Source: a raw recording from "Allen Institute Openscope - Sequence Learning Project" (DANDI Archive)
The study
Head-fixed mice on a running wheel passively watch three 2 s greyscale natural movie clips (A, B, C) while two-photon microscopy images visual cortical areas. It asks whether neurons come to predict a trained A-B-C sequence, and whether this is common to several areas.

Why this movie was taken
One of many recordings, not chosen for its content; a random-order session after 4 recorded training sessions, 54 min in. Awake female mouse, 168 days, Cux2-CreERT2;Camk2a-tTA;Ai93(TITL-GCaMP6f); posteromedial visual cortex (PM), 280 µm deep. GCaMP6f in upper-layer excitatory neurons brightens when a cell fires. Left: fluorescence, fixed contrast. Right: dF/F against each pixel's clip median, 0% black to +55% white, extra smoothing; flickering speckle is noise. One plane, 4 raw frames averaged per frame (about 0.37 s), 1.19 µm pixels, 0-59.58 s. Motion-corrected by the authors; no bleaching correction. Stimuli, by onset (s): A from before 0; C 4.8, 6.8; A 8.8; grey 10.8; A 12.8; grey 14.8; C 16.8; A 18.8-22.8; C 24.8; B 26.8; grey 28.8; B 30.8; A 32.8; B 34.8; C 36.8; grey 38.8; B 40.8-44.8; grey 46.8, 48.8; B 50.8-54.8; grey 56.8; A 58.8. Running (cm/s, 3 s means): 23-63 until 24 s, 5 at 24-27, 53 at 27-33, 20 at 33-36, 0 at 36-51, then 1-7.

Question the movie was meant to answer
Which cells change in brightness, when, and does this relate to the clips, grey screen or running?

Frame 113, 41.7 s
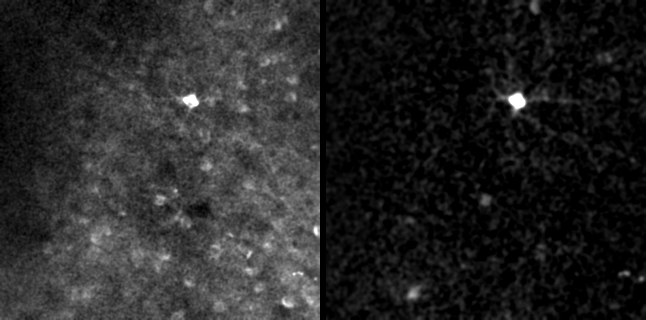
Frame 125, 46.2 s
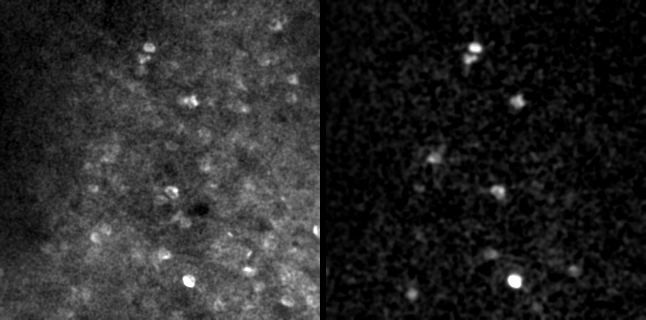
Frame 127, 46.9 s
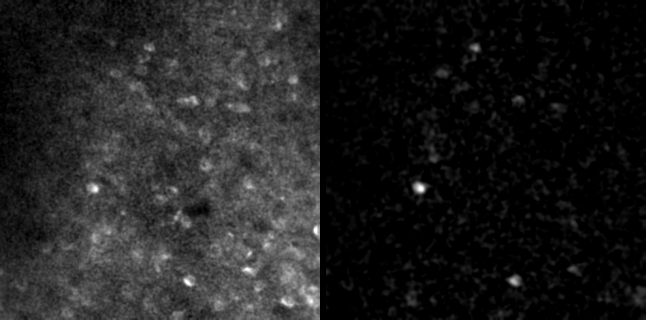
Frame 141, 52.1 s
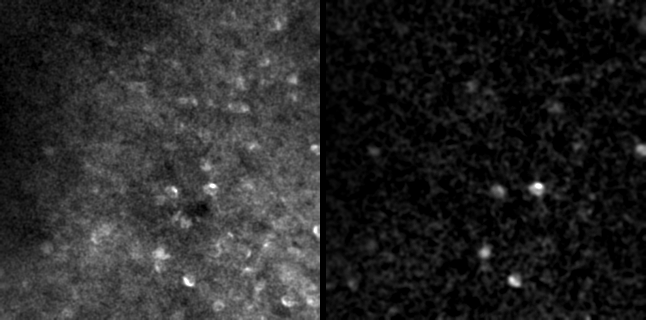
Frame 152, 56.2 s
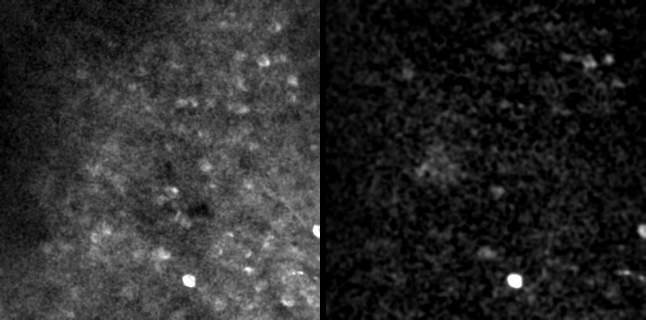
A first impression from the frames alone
Grey neuron may rise once per 2 s slot in uninterrupted grey, as if timing the next clip. The notes record modest rises late in both consecutive greys (48.8 and 50.6 s), and the cell is weakly raised at 49.2 s and clearer at 51.0 s. In isolated greys it also builds to a peak near the end (11.9, 16.8, 30.5 s). If it truly falls between the two rises with no change on the screen, luminance or slow release from suppression would not explain it. A learned 2 s rhythm or anticipation of the next onset could (inference). The signal here is weak and there is only one full grey-grey pair, so chance is a serious rival.

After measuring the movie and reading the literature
Grey-screen neuron: one double rise, no clock shown
A mouse visual neuron that becomes active when the screen goes blank brightened twice in one four-second blank, but only 1 of the 12 responding traces checked did so on the two-second schedule, and the same neuron was already blank-selective before any recorded training, so a learned clock is not shown.

Neurons held down by pictures and freed by a blank screen are a normal part of visual cortex. The question was whether one such neuron in area PM keeps a learned 2 s beat when the blank continues unbroken. The deciding test, an average over all grey-grey runs in whole sessions before and after training, could not be run here.

What is seen is real but small: one cell, one 4 s blank. The neuron brightens in 7 of 7 grey slots. In the blank from 46.8 s it reaches 14% at 48.8 s, falls to 1% at 50.3 s and jumps to 24% at 50.6 s, with peaks 9 and 15 SD above quiet frames. Drift, whole-field brightness and the steadiest other regions do not explain it.

The pattern did not generalise. A peak-dip-peak rule that catches this event flagged 1 of 12 responding traces as slot-locked, namely this one; 0 of 8 in other movies. Two earlier versions of the rule missed the visible event and were discarded.

The same field was recorded 11 days earlier, with no earlier training on record, and the matching neuron was already grey-selective. In one of its two double greys it rose through the unseen boundary to 75% and stayed near 60%, although the start of that run is cut off. In 1 of 4 complete isolated greys it dipped between two peaks; the second may touch the next clip's onset. Grey selectivity and late rises therefore did not need the training.

Several measurements favour the first reader. In the main movie all seven slots peak late and 0 of 5 isolated greys show a dip within the slot. The second naive double grey has a weak peak pair at nearly the same phases, about 2.4 SD deep. In a simple no-clock simulation with assumed firing rates, two events with a trough occur in 0.4-10% of blanks, and with a peak near the boundary in 0.1-2%. The event was selected after viewing, so this is not a significance test, but weak entrainment remains possible. Naive sessions also used 2 s slots, so they rule on training, not on exposure within the session.

The nearest paper, PMC13496207, describes passive PM and parietal cells that ramp up in grey, exist in naive mice and continue through omitted stimuli, and attributes this to recovery rather than prediction. PMC12094227 and PMC10849505 report related ramps, the second also a trained rise at an omitted element. The cause in this cell is inferred, not tested.

Verdict: a real double rise in one cell, most likely variable grey firing; a clock is unsupported, not excluded.

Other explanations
1. Learned 2 s timing from A-B-C training (about 5%). For: late phases in 7 of 7 main slots; low probability under the simple no-clock simulation. Against: grey selectivity and late rises already present before recorded training; 1 of 12 responding traces locked.
2. Unlearned or within-session 2 s entrainment (about 8%). For: naive run at 34.8 s peaks weakly at the same phases. Against: naive run 1 rises through the boundary; 0 of 8 responding traces in other movies locked. Naive sessions also used 2 s slots, so they do not exclude this.
3. Irregular shared input or arousal changes in grey (about 10% as a separate cause; overlaps the best explanation). For: two naive grey cells about 20 px apart correlate at 0.67, and 0.90 in the run at 34.8 s. Crosstalk not excluded, pupil not available.
4. Screen event, motion or focus artefact at the boundary (about 2%). Against: drift at most 0.3 px, steady ROIs flat, no field transient. The screen was not recorded.
5. Noise (below 1%): z of 9 and 15 with a soma-shaped brightening.
Projection, averaging, excerpting: single plane, so no projection. Averaging 4 raw frames (0.37 s) could blur several spikes into one event or shift a peak by a frame, but could not create two peaks 1.9 s apart. dF/F display scaling was bypassed by measuring the left panel. Choosing one 60 s excerpt with one pair could well have produced an apparent rhythm by selection.

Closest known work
Nearest: PMC13496207 (opened passages). L2/3 in area PM and PPC, passive mice. Same: stimulus-inhibited cells ramp up in grey, are present in naive animals, continue through long or omitted intervals and plateau after about 4 s; attributed to recovery, not prediction. Differs: brief grating-plus-tone stimuli, population averages. Left as new here: only an anecdote, one grey-active PM cell re-found across 11 days.
PMC12094227 (opened passages): visual cortex ramps without interruption through an omitted image. Differs: Neuropixels, change-detection task.
PMC10849505 (opened passages): V1 L2/3 cells ramp to the end of an 800 ms grey at baseline, not significantly changed by training. It also reports a post-training rise when an omitted element was due, the nearest support for the timing idea.
PMC8397766, PMC8397750 (not opened; abstracts): week-scale stability and drift of V1 movie responses.

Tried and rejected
A window-average rule for a slot-locked dip found 0 of 34 but also missed the visible target event, so it counts for nothing. A dip rule with a median-deviation noise estimate again missed the target because large transients inflated the noise; also discarded. The frame-difference noise version finds the target and is the one used. The pooled mean of 34 traces has peaks near +2.0 s (0.38) and +3.4 s (0.33) with 0.22 between, SEM 0.06-0.10: 1.4 s apart, cells not independent, inconclusive. Running as sole gain factor: the three large main responses came during running, but the still naive mouse gave up to 75%. After the unseen boundary the cell was at 54% of its boundary value 0.8 s later, against 28-35% after real onsets in 3 strong cases and 24% and 65% in 2 weak ones: suggestive only. My first chance figures (6% and 20%) assumed two events were given; the simulation in a check is stricter.

